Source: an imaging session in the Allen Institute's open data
# Running quiets the visual cortex between pictures, and eye movements stir it

Running is known for turning up the visual cortex of the mouse. In this patch of layer 2/3 it also turned the background down. When the mouse ran, the excitatory cells lost about three fifths of their activity between pictures, while their summed activity during a repeated picture stayed the same. They responded about half as much again to a change of picture. When the mouse stood still, a repeated picture barely lifted the population above its own background. A flick of the animal's eyes then drove the cells harder than the picture changes it had been trained to notice.

These contrasts are visible because this mouse split its time almost evenly between sprinting and standing, and switched dozens of times while the same pictures went by.

## The circuit and the experiment

Layer 2/3 of primary visual cortex receives visual input largely through layer 4 and passes its output to higher visual areas. Its excitatory cells fire rarely and are held in check by local inhibitory neurons. They also receive signals about movement and arousal, so their output depends on the animal as well as on the scene.

Here 253 excitatory cells, 175 micrometres deep in a 107-day-old male, were imaged 31 times a second with the calcium indicator GCaMP6f. The mouse had learned to lick for water when a flashed photograph changed, and had seen these eight photographs in nine earlier sessions. This was its first passive session, with the spout withdrawn and nothing to earn.

For an hour, a picture appeared for a quarter of a second every three quarters of a second, with grey in between. The picture changed 353 times, and 182 flashes were omitted. Five minutes of blank grey came before and after, and the session ended with ten showings of a 30-second film.

"Activity" below means the summed size of calcium events per unit time. Such events mostly reflect bursts, because imaging of this kind often detects fewer than one in ten single spikes (Huang and colleagues, 2021). Ranges in brackets are 95% confidence intervals within this one session.

## A few cells do most of the signalling

The median cell produced 0.7 events a minute during the flashes. A typical event raised its fluorescence by 24% and fell to half in about 0.23 seconds, while one event in twenty more than doubled the fluorescence. Just 17 cells supplied half of all activity. The average flash drew events from 2.7 cells, about 1% of the population, and 23% of flashes drew none.

Even so, 141 cells (56%) distinguished among the pictures. They were selective but unreliable: on average, such a cell produced an event on 6% of the repeats of its favourite picture. A third of them peaked only after the picture had vanished. One exceptional cell answered the disappearance of one photograph on 94% of flashes during running and 51% at rest, against 3% for the other photographs.

Sparse, selective responses are the known behaviour of these cells with familiar pictures (Garrett and colleagues, 2020). The likely cause is that inhibition keeps most cells well below the threshold for a burst. In that regime, small shifts of input can make large differences to output.

## Running quiets the gaps between pictures

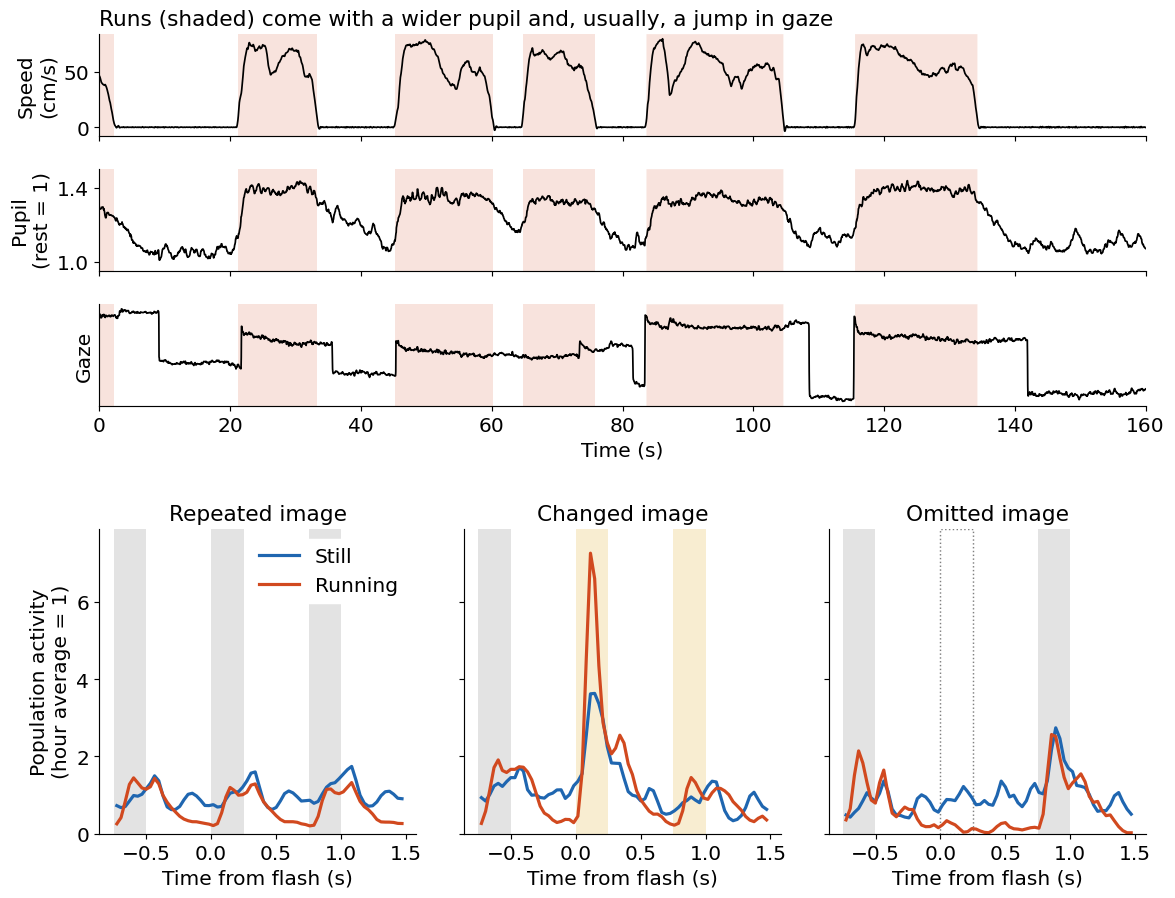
The upper traces show the mouse's two states. It ran for 45% of the hour, typically at 50 cm/s in bouts of about 14 seconds, with a pupil 29% wider than at rest. The lower panels show the population in each state, with flashes shaded.

During running, activity in the late part of the grey gap fell to 0.39 of its resting level (0.32 to 0.46). The fall was widespread: 213 cells went down and 28 went up. Activity during a repeated picture stayed about the same, at 0.94 of its resting size (0.74 to 1.17). The response to a changed picture grew 1.46-fold (1.13 to 1.92). Over the whole flash cycle, running lowered activity by only about a fifth.

Running therefore transformed the contrast between picture and background. At rest, the population was only 1.06 times as active during a repeated picture as during the gap. In the running mouse it was 3.0 times as active.

The steady total for repeats hid two opposite changes. Cells preferring the picture became 1.35 times as active (1.04 to 1.71), while the others fell to 0.54 (0.44 to 0.67). Measured from its level just before the flash, the cells' fluorescence rose 2.4 times as far during running (1.9 to 3.1). The familiar boost from running (Niell and Stryker, 2010) was thus present even for a repeated picture.

The quieting of the gaps was similar at slow and fast speeds, in both halves of the hour, and at matched eye positions. Shaking of the brain is an unlikely cause, since the typical cell's baseline brightness and noise differed by less than 1% between states. It also survived stricter removal of the glow from surrounding axons and dendrites, the neuropil, whereas the small fall over the whole cycle did not.

Arousal probably accounts for part of it. In the standing mouse, cells produced 1.3 events a minute in the gaps when the pupil was narrowest and about 0.9 when it was widest. During running they produced 0.4.

In other experiments, arousal suppresses spontaneous firing (Vinck and colleagues, 2015), and running steadies the membrane voltage of cortical cells (Bennett and colleagues, 2013; Polack and colleagues, 2013). A steadier cell crosses threshold less often by accident, which in a model lowers activity while improving reliability (Christensen and Pillow, 2022). That is a plausible mechanism here.

## One flash uses up the response to a change

A changed picture drove the population 4.2 times as strongly as a well-repeated one during running (3.4 to 5.2), and 2.7 times as strongly at rest (2.2 to 3.3). The response peaked about 0.11 seconds after onset in both states. By the second flash of the new picture it was already down to the level of later repeats, and it declined little further. The advantage of a change was concentrated at picture onset: across both states it was 2.9-fold while the picture was on and 1.5-fold just after it went off.

Recovery began quickly. After a single omitted flash, the same picture evoked 1.8 times its usual response during running (1.3 to 2.7). At rest the gain was smaller and uncertain, at 1.25 (0.9 to 1.7). The number of repeats before a change made no difference to the change response (correlation −0.01), although changes were always at least ten flashes apart. Pictures that had been absent for longer returned slightly more strongly (correlation 0.17).

This pattern needs no expectation on the part of the circuit. Synapses that weaken after one use and recover over seconds would produce it, and models with such synapses can solve this task (Hu and colleagues, 2021). The changes still registered in behaviour despite the lack of reward: the running mouse slowed by 4.8 cm/s after a change, against 1.4 cm/s after a repeat.

## The apparent omission signal is resting activity coming back

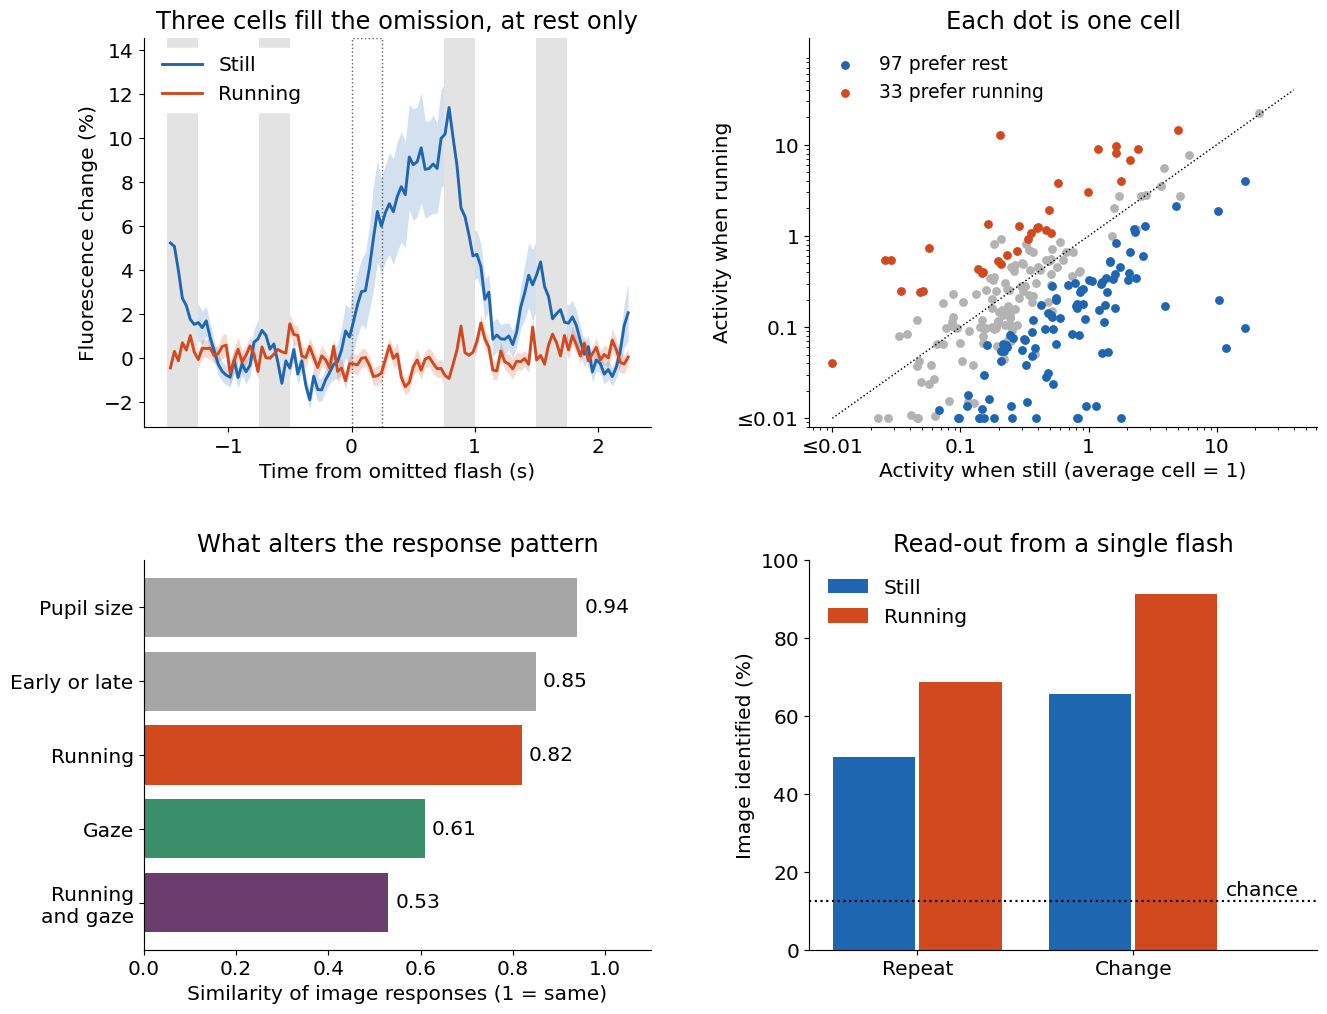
An omitted flash produced no population burst. At rest, activity simply continued at about the level of an ordinary gap. During running it sank to 0.16 of the resting level (0.10 to 0.24), or about one event per cell every four minutes.

Three cells, shown at upper left, nevertheless looked like detectors of the missing picture. Their average fluorescence climbed through the omission and collapsed when the next picture arrived, although each fired on only 13 to 22% of resting omissions. They supplied half of the population's activity during omissions at rest, and they were the top three in each half of the hour.

Their behaviour at other times suggests a plainer account. They supplied a quarter of resting activity in ordinary gaps, and they were also active during the final five minutes of blank screen, when the mouse stood still and no picture was due. Omissions took them to only 1.2 times that blank-screen level, whereas pictures pushed them down to 7% of it. Running all but abolished their omission activity, leaving 1%.

These appear to be cells that fire spontaneously at rest and are inhibited by pictures, so that an omission gives them time to recover. Electrical recordings in the same task likewise found ramps that continue through omissions, with no distinct response to the missing picture in visual cortex (Nitzan and Buzsáki, 2025). VIP interneurons, an inhibitory class, are known to ramp up during omissions (Garrett and colleagues, 2020). In the running mouse, any such ramp released almost no detectable activity in these excitatory cells.

## Running and gaze each change which cells respond

Running did not scale all cells alike, as the upper right panel shows. Over the whole flash cycle, 97 cells were reliably less active during running and 33 more active, where chance would give about six of each. The typical suppressed cell kept one fifth of its activity, and the typical enhanced cell tripled it. Nearly nine in ten enhanced cells were picture-selective, against about half of the suppressed cells. Among the twenty most active cells, 16 or 17 kept their place between separate samples of the same state, but only 9 to 11 did so across states.

Some of this turnover probably begins at the eye. In 61 of 74 clear starts, the eye made a rapid sideways jump, a saccade, in one particular direction within a second of the first step. It typically jumped back about three seconds after the mouse stopped. The running mouse thus viewed the pictures from a different eye position.

The lower left panel partly separates these influences. It gives the similarity between patterns of which cell answers which picture, where 1 means as alike as two samples of one condition. In the resting mouse, pupil size hardly mattered (0.94), and the early and late halves of the hour were similar (0.85). Running, with horizontal gaze matched, lowered the similarity only to 0.82. A different gaze at rest lowered it to 0.61, and both together to 0.53. Giving quiet cells equal weight enlarged both effects, to 0.58 for running and 0.40 for gaze. Eye position thus mattered at least as much as locomotion did. Gaze presumably acts by sliding the picture across the cells' receptive fields, and running by altering their excitability.

The running population was the more informative one. Events from a single flash identified the picture 71% of the time during running and 51% at rest, where chance is 12.5%. The advantage held for both repeats and changes (lower right), and with gaze restricted to a narrow range. Running did not create a wholly different code, however. A read-out fitted to the resting cortex worked better on the running cortex (65%) than on the resting cortex itself. A shared core of selective cells seems to persist and to become clearer.

The continuous fluorescence, including fluctuations too small to count as events, did better still: 98% during running and 75% at rest. The neuropil also carried picture information, so not all of this can be credited to the cell bodies. Still, the rare bursts clearly understate what this tissue registers about the picture.

## At rest, a saccade outdoes a picture change

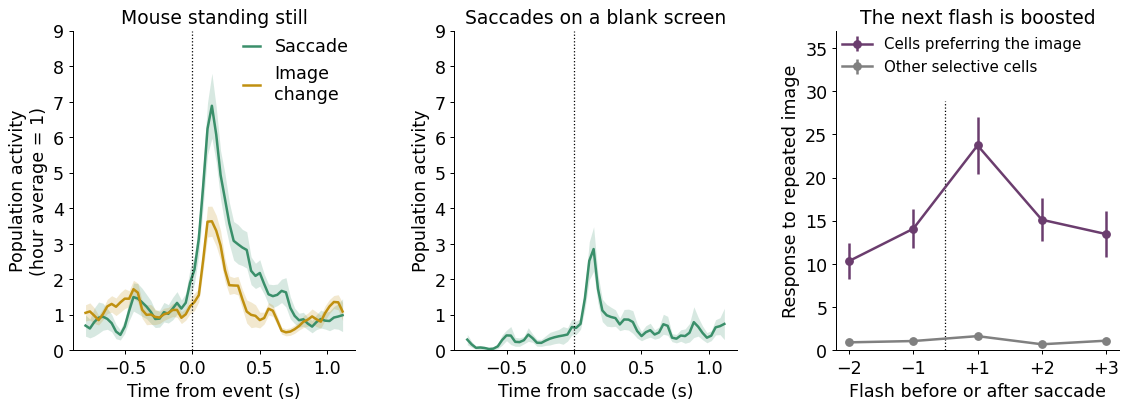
Across 256 saccades made away from picture changes, population activity in the next third of a second was 3.9 times that at matched moments without one (3.4 to 4.4). It peaked about 0.15 seconds after the eye moved. In all, 143 cells took part, as many as were selective for pictures.

In the standing mouse, shown at left, a saccade evoked 1.8 times the activity of a picture change (1.4 to 2.4), or 1.4 times by a stricter count of events. The wheel was still for a second on either side of these 81 saccades, and the response was unrelated to how much the brain shifted. More than four in five went in the return direction, and the few others did not clearly outdo a change. During running the order reversed, and changes were the stronger event. Overall, return saccades gave larger responses than those in the direction that accompanied running, 5.5-fold against 2.7-fold, although direction and behavioural state were entangled.

A picture was not required. On the blank screen (middle), 38 saccades, most made while running, raised activity 4.3-fold (2.5 to 7.8), from a lower baseline and to a lower peak. Mouse visual cortex is known to receive a non-visual saccade signal from the pulvinar nucleus of the thalamus, which persists when the retina is silenced (Miura and Scanziani, 2022). That input is a likely contributor, though the edges of the screen also move across the retina and could drive cells.

Saccades also altered the next response (right). When the eye moved early in the grey gap, cells preferring the current picture answered its next repeat 2.5 times as strongly as on matched flashes (1.9 to 3.3). Most of the boost was gone one flash later. An attractive guess is that the displaced picture lands on unadapted inputs, so that an old picture briefly counts as new. A general increase in gain fits too: other selective cells rose by at least as large a factor from their much lower level, though the saccade had already lifted them before the picture appeared. Either way, a surge of activity in this layer does not by itself mean that the picture has changed.

## The pictures fade, but the quiet cells answer a film

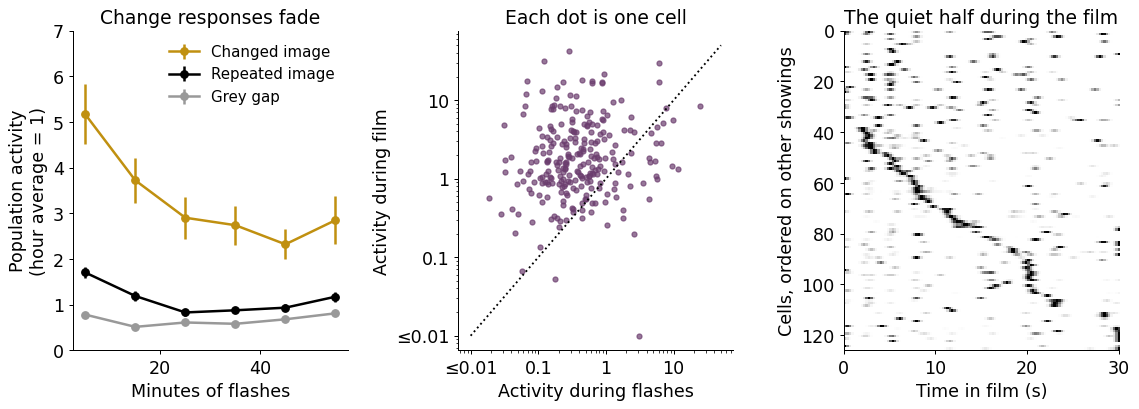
Over the hour, the response to changes weakened, as the left panel shows. In the last twenty minutes it was 0.59 of its size in the first twenty (0.43 to 0.79), with nearly the same decline in running and at rest. Responses to repeats fell to 0.72. Drowsiness is a poor explanation, because the pupil during running grew 22% wider over the same period. A failing signal is also unlikely: baseline fluorescence fell by only 3%, and activity in the gaps held up. Slow habituation to unrewarded pictures is plausible, though a small drift in focus cannot be excluded.

The film then drove the same population to 3.5 times its average activity during the flashes. Of the 253 cells, 215 became more active, and 153 fired at repeatable moments in the film. These included 70 of the 112 cells that had shown no picture preference.

A cell's activity during the flashes said little about its activity during the film (middle). The rank correlation between the two was 0.14, against more than 0.8 between separate samples of either stimulus. The quieter half of the population supplied 11% of activity during the flashes and 47% during the film, in which many of these cells fired at their own particular moments (right). The pupil was wider during the film, but film activity stayed nearly as high after the mouse stopped running.

The silence of most cells during the flashes therefore probably reflected what they were being shown. A moving film offers many more features than eight photographs and gives inputs less chance to adapt to any one of them. This session cannot separate those advantages from the greater familiarity of the photographs, or from the film's coming last.

## What this session suggests

In this one field of one mouse, the excitatory layer worked in two modes. At rest, a broad scatter of cells was active without pictures, and eye movements produced larger surges than picture changes did. During running, that background fell away, a smaller and more selective group of cells took over, and changes stood out sharply.

Voltage, inhibitory neurons and thalamic input were not recorded, so the mechanisms remain inferences from other work. The measurements do show that the response to a familiar picture depended strongly on three things besides the picture: whether it had appeared a moment earlier, whether the animal was running, and what its eyes had just done.

